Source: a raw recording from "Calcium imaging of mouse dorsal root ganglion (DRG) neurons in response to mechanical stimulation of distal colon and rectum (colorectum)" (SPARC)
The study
Colorectum, spinal nerves and T12 to S1 DRGs were removed together and kept in Krebs solution at 32–34°C. The colorectum was distended, sheared by flow and then perfused with chemicals, to characterise which sensory neurons respond and in which ganglia they lie.

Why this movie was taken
It is one of many recordings, not chosen for what it shows. It is an L5 DRG of mouse 20201008 (saline group), recorded during graded colorectal distension (15 to 60 mmHg, read from the file name). VGLUT2 sensory neurons express GCaMP6f (brighter when calcium rises); widefield. Only a small share of the neurons serve the colon. Left: fluorescence, reduced in size. Right: the same field aligned, each spot's rise over baseline relative to its surroundings (black none, white 7%), lightly smoothed; it hides field-wide changes, and focus shifts, movement or debris can light it up; rings or crescents are probably dust. 175 frames, one in 7 of 1225, so brief events can be missed. Frame times, stimulus onsets and scale are not recorded; complete recordings of this series last about 30 to 35 s.

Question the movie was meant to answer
Do any neurons in this ganglion change calcium during colorectal distension, and if so where, when and for how long?

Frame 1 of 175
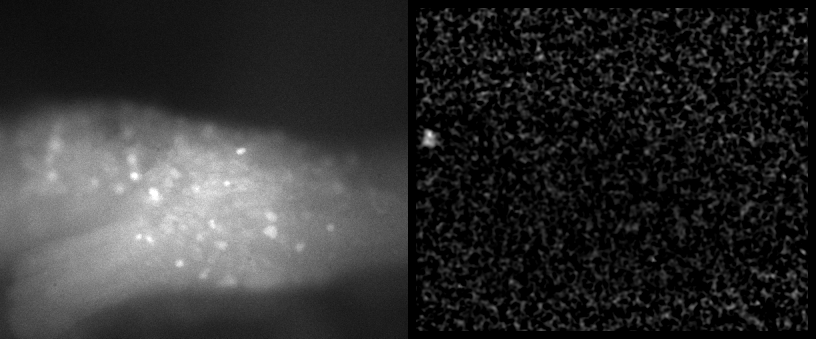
An L5 dorsal root ganglion holds the cell bodies of sensory neurons, each sending one axon branch to the periphery and another to the spinal cord. Most L5 neurons serve the hindlimb. In the same kind of mouse preparation only 7 of 791 colorectal afferents lay in L5, and all seven were high-threshold (PMC6513768), so few or none may be expected here. When distension stretches the gut wall, mechanosensitive endings depolarise and fire. Spikes that reach the soma open voltage-gated calcium channels, and GCaMP6f brightens, rising quickly and fading over a second or two as calcium is pumped out or sequestered. The graded pressure steps test whether any soma here receives such spikes, and at roughly what threshold.

The ganglion now looks mostly quiet. Scattered somata stand out within its hazy body, but that steady brightness probably reflects reporter level, resting calcium or depth, since these cells show no rise over baseline. The exception is one compact, soma-sized spot at the outer end of the broad upper lobe, already about 5% above baseline. It could be a neuron with raised calcium, spontaneously active or already driven, but no sharply focused soma is obvious there and debris could mimic it. Whether it decays like a calcium transient will help decide.

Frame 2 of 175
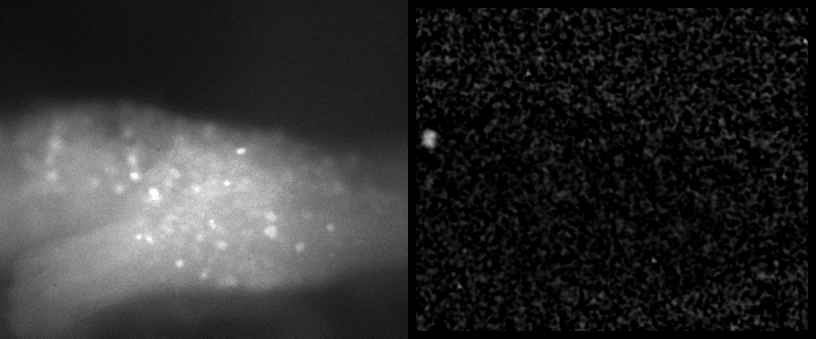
No additional neuron has joined in. The somata across the ganglion stay at their resting calcium, with only fine grain over them that does not settle on any cell body, so no volley from the gut is visibly reaching these cells yet. The ganglion has not moved either, so nothing suggests that pressure has begun to pull on the gut and its nerves.

The one raised spot, at the outer end of the upper lobe, holds its place and roughly its strength. If this recording runs the usual 30 to 35 s, only about 0.2 s has passed. A soma's GCaMP6f signal would probably fade little in that time, and repeated spikes could hold it up, so persistence fits a neuron with raised calcium. It fits a fixed speck or a slight focus offset just as well. The spot's staying put does argue against random noise, but a clear decay or a second rise is still needed to call it a neuron.

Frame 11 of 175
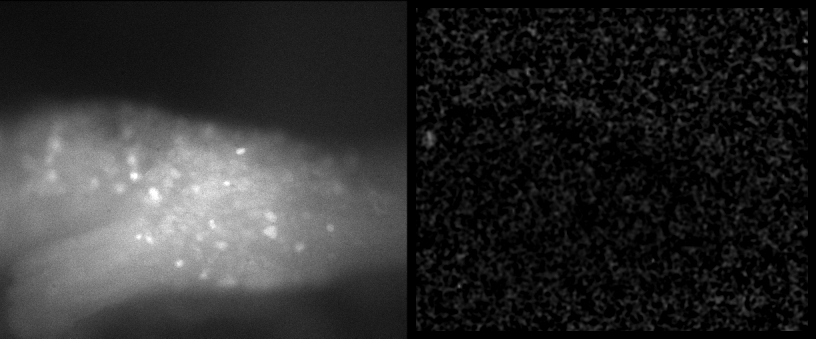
The neuron at the outer end of the upper lobe is clearing calcium after firing that began before the recording. Its signal falls steadily in place, without a new rise, to a little under half its first value by frame 11. If the recording lasts the usual 30 to 35 s, that takes about 1.7 to 2 s. Once spikes stop, calcium channels close, pumps, exchangers and internal stores remove the calcium, and the reporter releases what it had bound. In other recordings from such somata GCaMP6f returns to baseline within 1 to 2 s (PMC6513768), so this slower fall suggests that a few spikes are still arriving.

The decay makes a fixed speck unlikely. The onset was missed, but it came before any sign of distension.

That sign comes at frames 9 to 10, when the whole ganglion is tugged slightly toward its narrowing end. A shift at this moment recurs in two other recordings of this ganglion, so it is probably the first pressure step pulling on the nerves. The active cell keeps fading through it and no other soma rises, so no response to the gut is visible yet.

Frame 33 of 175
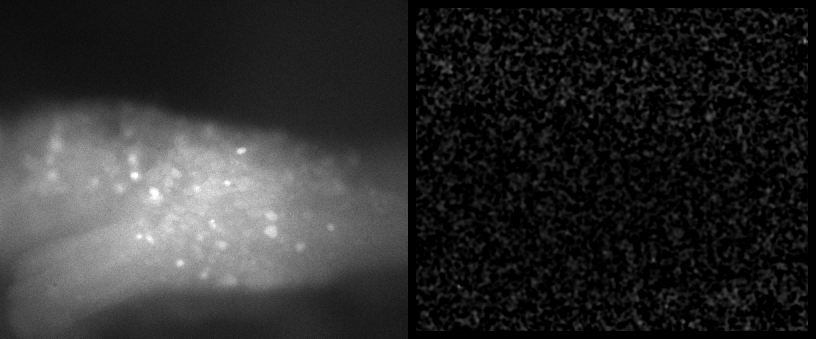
The ganglion goes quiet while the gut is probably held at its first pressure step. The neuron at the outer end of the upper lobe finishes returning to baseline: its weakening signal sinks into the background grain by about frames 22 to 25 and does not come back. Counted from the start, that decay took roughly 4 to 5 s if the recording lasts 30 to 35 s, long for a single burst, so sparse spikes probably slowed it. The silence that follows lasts about 1.5 to 2 s.

The whole ganglion stays slightly displaced through this interval and springs back at frame 33. Its hold, about 4 to 5 s, matches the 5 s steps used with this preparation in other work (PMC6513768), and the same hold and return occur in two other recordings of this ganglion. The lowest step therefore drives no visible soma, nor does its release.

Weak flecks appear briefly near the upper side, but they do not persist at one place, so they are not calcium transients. The bright somata stay steady, which fits resting reporter signal rather than activity.

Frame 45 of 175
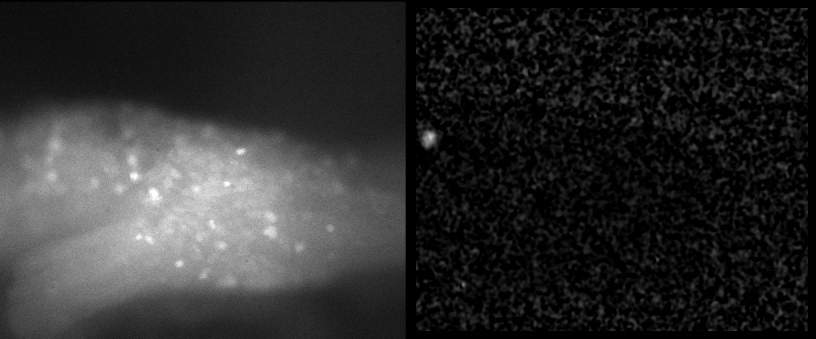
The neuron at the outer end of the upper lobe fires again. The same soma-sized site that was fading at the start lights up afresh, absent at frame 42, just visible at 43 and strong by 45, so if the recording lasts 30 to 35 s it rose within about 0.4 to 0.5 s. That abrupt rise suits spikes reaching the soma and opening its calcium channels. In this kind of preparation a single spike usually brightens a soma by more than 3% (PMC6513768), so this rise of about 5% may need only one or a few.

The whole ganglion shifts again at frames 41 to 42, further than before. Two other recordings of this ganglion shift at the same moment, so this is probably the second pressure step. The neuron rises about 0.3 to 0.5 s after the shift begins, as a stretch-driven response might. But the same cell was active before the first step, and was silent when that step began, so coincidence with spontaneous firing remains possible. The displacement lights no other soma, arguing against a movement effect; no volley accompanies it.

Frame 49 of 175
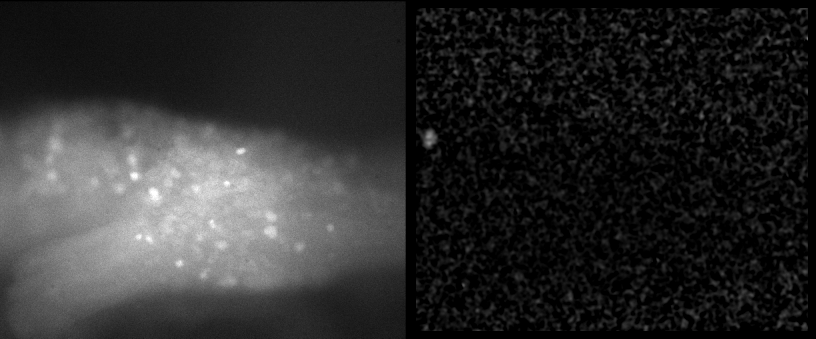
The neuron at the outer end of the upper lobe has passed its calcium peak and is starting to clear the load. Its signal peaks at frames 46 to 47, then weakens in place to about 60% of maximum, still well above the background grain. If the recording lasts 30 to 35 s, the whole interval spans about 0.7 to 0.8 s. A fast rise, brief peak and slower fall fit one or a few spikes: calcium entry stops, and extrusion and uptake into stores then outpace it. Sustained firing would more likely have held a plateau, although sparse spikes could still be slowing the decline.

This time course strengthens the case for a neuron over debris or movement, because the ganglion stays displaced while the signal falls. Pressure is therefore probably still held, and if stretch drove this cell, it is already adapting. No other soma rises above the grain, so the activity remains confined to one cell, and spontaneous firing remains as likely as a brief response to the step.

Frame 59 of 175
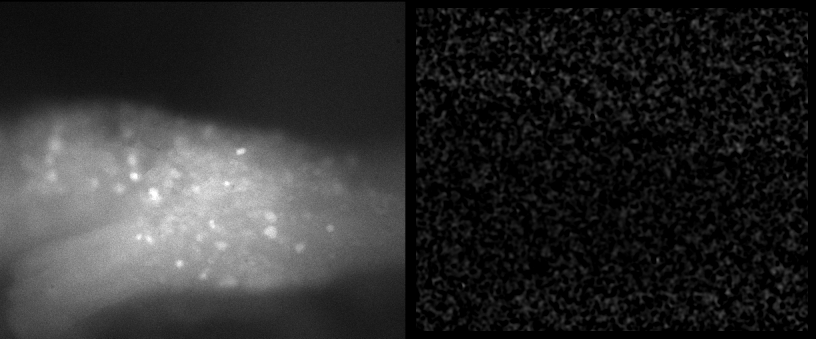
The neuron at the outer end of the upper lobe has cleared its calcium load, completing one discrete transient. Its signal weakens in place without a second rise, is only a faint trace by frames 54 to 56, and is lost in the background grain from about frame 57 or 58. If the recording lasts 30 to 35 s, the whole event took about 2.5 to 3 s from onset. It falls nearly twice as fast as the decay seen at the start, which fits a short burst, or a single spike, followed by uninterrupted calcium removal and GCaMP6f unbinding.

The ganglion stays displaced, so the second pressure step is probably still held. In other recordings, many stretch-sensitive colorectal afferents keep firing while pressure is held; this cell does not. If stretch drove it, it would fit a rapidly adapting ending that signals the onset of a step rather than its level. A spontaneous burst, or a neuron serving another target, is equally possible. No other soma rises consistently, so the held step produces no sustained or shared response here.

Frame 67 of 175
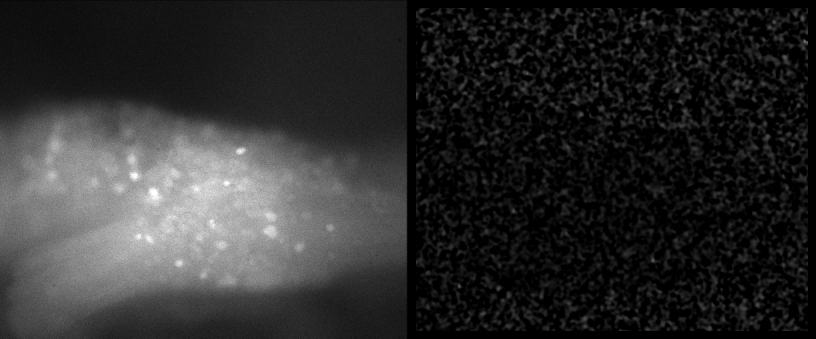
The second pressure step probably ends here without a visible response. The displaced ganglion springs most of the way back at frame 65, as it does at about the same frame in two other recordings of this ganglion, and neither the last second of the hold nor the release excites the neuron at the outer end of the upper lobe. Its site stays within the background grain. If the recording lasts 30 to 35 s, the interval adds about 1.5 s of silence, although one or two spikes in a deep cell could raise calcium too little to see.

No other soma clearly joins in. One weak fleck toward the ganglion's narrowing end stands out in frame 62 but fades within about two frames, too brief for the decay of the earlier transients, so it is probably noise. A very faint patch near the ganglion's upper side, where the upper lobe meets the main body, is just emerging in frames 66 and 67; it is too weak to call. The bright somata stay steady, consistent with unchanged resting calcium.

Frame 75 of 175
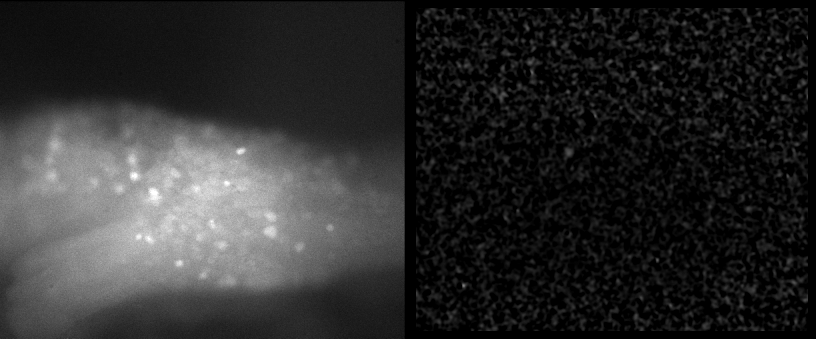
A second neuron may be taking up calcium slowly. A weak, soma-sized patch strengthens near the ganglion's upper side, where the upper lobe meets the main body. It is barely above the grain at the start, discernible by frames 70 to 71, and clearer and more compact by frame 75. If the recording lasts 30 to 35 s, this climb takes well over a second, slower than the abrupt rise of the upper-lobe cell. Gradual accumulation fits low-rate or building firing, in which each spike adds calcium before the last load is cleared.

No bright soma marks the spot, so the cell is probably dim at rest or deep, and the rise is only about 1%, no larger than fluctuations in some bright somata.

The ganglion is pulled over again at frames 74 to 75, further than in the two earlier shifts and at the same moment as in two other recordings, so a third pressure step has probably begun. The patch was already rising while the ganglion was at rest, so neither this step nor its movement started it. The upper-lobe neuron stays silent as the step begins.

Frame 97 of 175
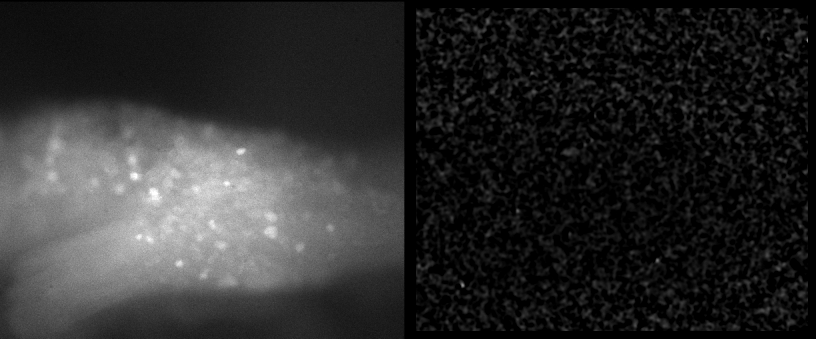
The possible second neuron, where the upper lobe meets the main body, keeps a small calcium load through most of the third pressure step. Its weak patch dips around frame 79, is strongest at about frames 81 to 85, then settles at a lower level that is still above its early baseline to the end of the interval. If the recording lasts 30 to 35 s, that is about 4 s. A dim or deep cell firing sparsely could hold calcium like this, but the rise is only about 1%, it fluctuates, and it began before this step, so it is not established as firing or as a response to stretch.

The ganglion stays displaced throughout, so pressure is probably held above the second step. The upper-lobe neuron, which fired just after the second step began, stays silent. A muscular afferent activated at one pressure should also fire at a higher one, so this silence argues against that cell encoding distension. No other soma responds. Two pinpoint signals persist, one over the nerve trunk and one low in the ganglion, but they are smaller than somata and do not decay, so they are probably specks exposed by the displacement.

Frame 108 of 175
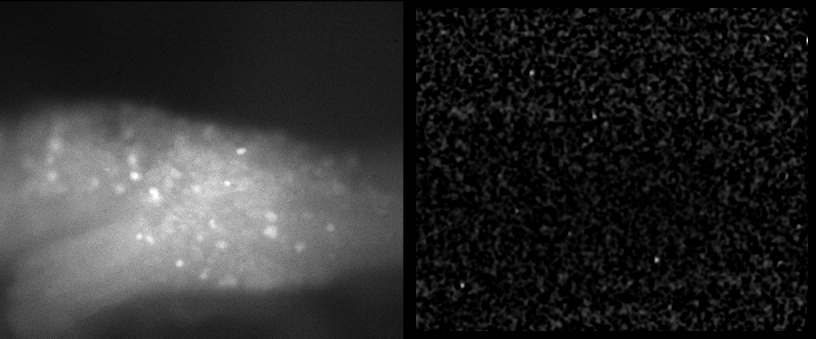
The third pressure step probably ends, and the weak patch where the upper lobe meets the main body fades after it. The ganglion springs back at frame 98. The patch is still present then, and falls to the grain by about frames 102 to 107, over roughly 1 to 2 s if the recording lasts 30 to 35 s. Because it outlasts the jump, it is not simply a product of the displacement; a dim cell clearing calcium would fade at this pace, but noise cannot be excluded at so low a level. The upper-lobe neuron does not fire again detectably.

At frames 106 to 107 the ganglion is pulled over once more, further than in any earlier shift. The same release and renewed pull occur within a frame or so of these times in two other recordings, so a fourth and highest step has probably begun. Several pinpoints and tiny crescents, which vanished on release, light up together with it, some in the bath where there are no neurons. They are probably camera specks or dust exposed by the shift. No neuronal volley accompanies the onset of the step.

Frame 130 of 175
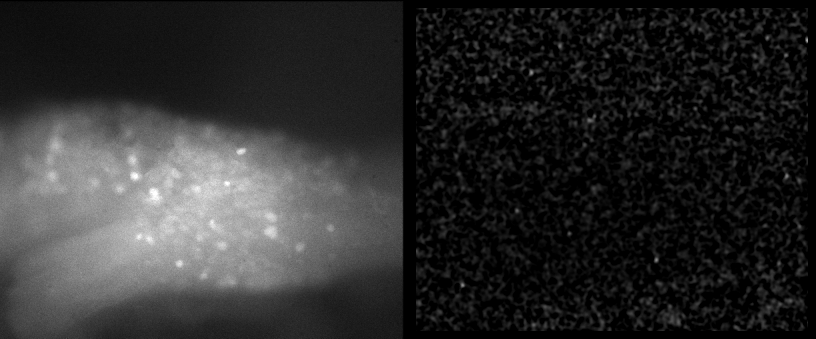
The highest pressure step is probably held through this interval, and the ganglion's sensory neurons give no clear response to it. The ganglion stays at its largest displacement, about a third of a soma's width, for about 4 s if the recording lasts 30 to 35 s. The upper-lobe neuron stays silent, now for roughly 12 to 15 s and through two steps stronger than the one it followed. In other recordings, raising colorectal pressure recruits higher-threshold afferents and strengthens firing in those already active; no such graded recruitment is visible, which fits few or no colonic neurons in view.

One doubtful exception is the weak site where the upper lobe meets the main body. A faint patch returns there about frames 111 to 114 and again, more diffusely, near 120, then is lost from about frame 123 although the pull continues. A dim cell firing a few spikes early in the step could do this, but the rise is again no more than about 1%.

The pinpoints and crescents flicker at fixed sites without a transient's smooth decay, supporting specks exposed by the displacement.

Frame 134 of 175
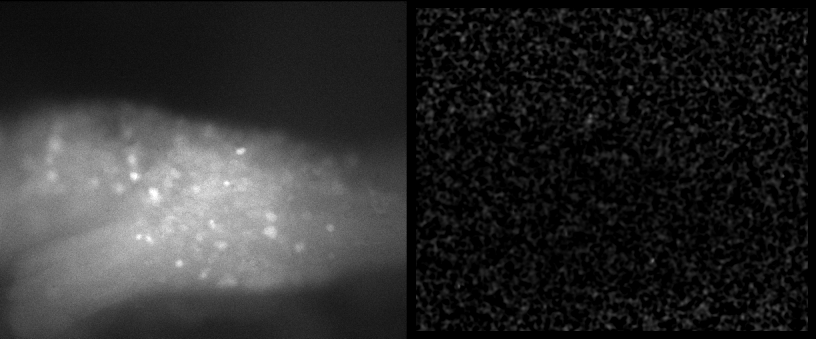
The highest pressure step is probably released here, and no neuron responds to the release. The ganglion springs back at frame 131, as it does within a frame or two in two other recordings, and most of the scattered pinpoints dim with it, too fast and too synchronously for somata clearing calcium. Over roughly 0.7 s, if the recording lasts 30 to 35 s, the upper-lobe neuron takes up no calcium again, no bright soma departs from its resting level, and the doubtful site where the upper lobe meets the main body stays in the grain.

One weak patch sits right at the ganglion's upper margin, farther along it than that doubtful site. It stays in place through the interval, barely above the grain. Brightness at this edge steps up and down with the ganglion's displacements, so the patch is more likely the margin settling in a slightly different position than a deep neuron with raised calcium.

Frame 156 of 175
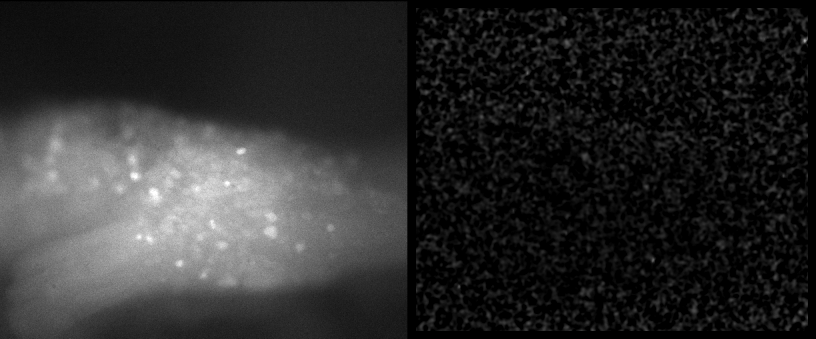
With pressure probably released, the ganglion's sensory neurons show no convincing calcium rise for roughly another 4 s, if the recording lasts 30 to 35 s. The ganglion stays back near its starting position throughout, so no fifth step is apparent, and no off-response follows the release. The weak patch at the upper margin is still discernible in frame 138, fainter by frame 141 and nearly lost in the grain from about frame 145, which fits the tissue edge settling back into place after the pull.

The upper-lobe neuron and the doubtful site where the upper lobe meets the main body stay silent. Within the upper main body, a faint patch hovers just above the grain from about frame 147 and is most distinct in frames 155 and 156. It could be the first few spikes of another neuron, but it neither grows nor decays clearly, so it is not yet an event. The point lighting up at the field's edge lies over bath, not neurons.

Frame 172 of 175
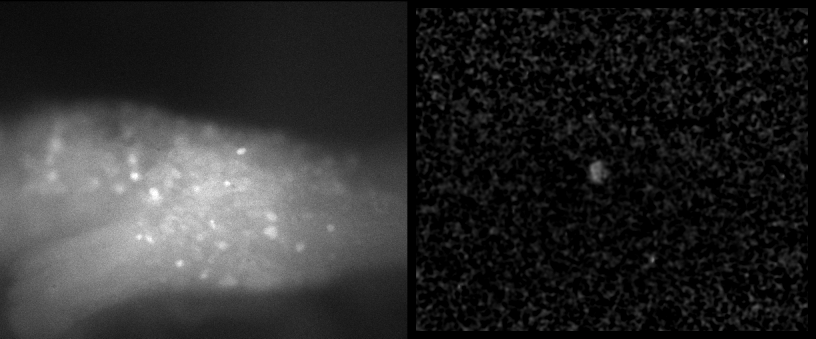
A neuron within the upper main body now fires for longer than the upper-lobe cell did. Its calcium rises from a diffuse patch in frames 158 and 159 to a compact, soma-sized one by frame 164, then holds near that level through frame 172, at about 3% above its surroundings. If the recording lasts 30 to 35 s, the climb takes about 1 to 1.5 s and the plateau at least 1.4 s. The upper-lobe cell was already dimming well within that time, so repeated spikes are probably replacing calcium as it is cleared.

The faint patch seen up to frame 156 lay less than a soma's width away, so whether it was the onset is unclear. Neighbouring bright somata stay steady and the ganglion does not move, making movement or a focus shift unlikely.

The firing starts about 4.5 to 5.5 s after the ganglion sprang back from its last and largest pull, and the cell was silent through all four apparent steps. It is therefore not a direct response to pressure. Spontaneous activity, input from another target, or a much-delayed effect of the distension fit better.

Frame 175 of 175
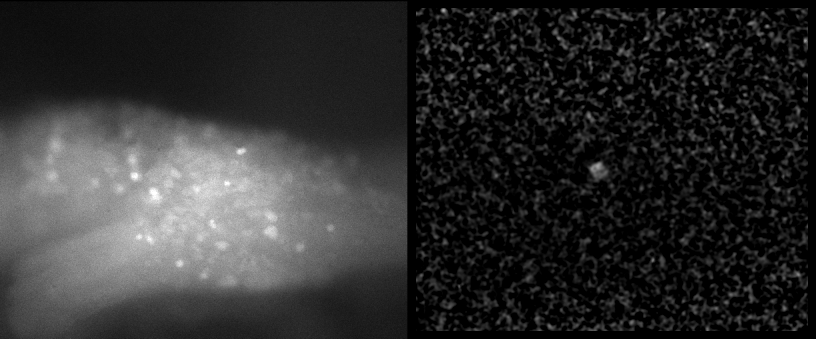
The neuron in the upper main body still holds its calcium high when the recording ends, so it is probably still receiving spikes. Its soma-sized signal stays in place at about the same strength through these last frames, about 0.5 s if the recording lasts 30 to 35 s. The plateau is now about 2 s long without clear decay, by which age the upper-lobe cell's second transient was nearly over. Slow calcium clearance in this cell could also prolong it. The grain strengthens everywhere in the last frame, even over bath, so the patch's slight brightening there is not evidence of faster firing.

No other soma joins, and the ganglion stays near its resting position. Overall, two neurons show probable calcium events: the upper-lobe cell twice, once before the first apparent step and once just after the second began, and this cell once, well after the last. A third, weak site remains doubtful. No cell fires at every step or more strongly at higher ones, so this activity looks more like sparse spontaneous or unrelated firing than pressure coding. Only a pressure trace and repeated distensions could settle that.

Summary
L5 sensory neurons fire when their peripheral endings are excited. Spikes reaching the soma open calcium channels, GCaMP6f brightens, and the signal fades as calcium is removed. Times assume a 30–35 s recording.

The ganglion itself seems to report the stimulus. It is pulled sideways four times, each time further, at about frames 10–32, 41–64, 74–97 and 106–130, and springs back between. Two other recordings of this ganglion show the same four pulls within a frame or two, so they are probably the four pressure steps (presumably 15, 30, 45 and 60 mmHg), each about 4–5 s.

Two neurons probably change calcium. The one at the outer end of the upper lobe is already decaying at frame 1, before the first step, and reaches baseline by about frames 22–25. It fires again at frame 43, peaks at 46 and is clear by about 58. The one in the upper main body rises over frames 158–164 and stays high to the end. A weak site where the upper lobe meets the main body (frames 66–101 and 109–122, about 1%) is doubtful. The other somata showed no convincing rise.

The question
Two neurons probably change calcium during this recording, but neither follows distension. The upper-lobe neuron is active for about 4–5 s from the start (onset missed) and for about 2.5–3 s from frame 43. That second event begins 0.3–0.5 s after the second step, yet the cell does not respond to the first, third or fourth step. The upper-main-body neuron is active for about 3 s or more, starting about 4.5–5.5 s after the last release. Frames 1, 45 and 175 show the sites; frame 130, in the highest step, shows both silent. This fits other work, where only 0.9% of colorectal afferents lay in L5, all high-threshold (PMC6513768). The step timing is inferred from tissue movement, and brief events may be missed.

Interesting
1. The ganglion's stepwise displacement, up to about a third of a soma's width, probably carries the pressure schedule. Confidence is high that it is stimulus-timed, because it repeats across three recordings; the pressures are assumed. Check it against the pressure log, then use it to time responses in other recordings of this preparation.

2. The upper-lobe neuron fires twice, the first time decaying about half as fast as the second. The first may have included continuing spikes. Its closeness to the second step may be chance or an onset response that then fails; confidence in a link is low. Repeat the 30 mmHg step several times and compare with undistended recordings.

3. The upper-main-body neuron starts only after distension has apparently ended. It may be spontaneous, serve another target, or reflect a delayed after-effect; confidence is good that it is active, low for its cause. Record for a minute after release and trace colonic neurons retrogradely to see whether either cell serves the gut.

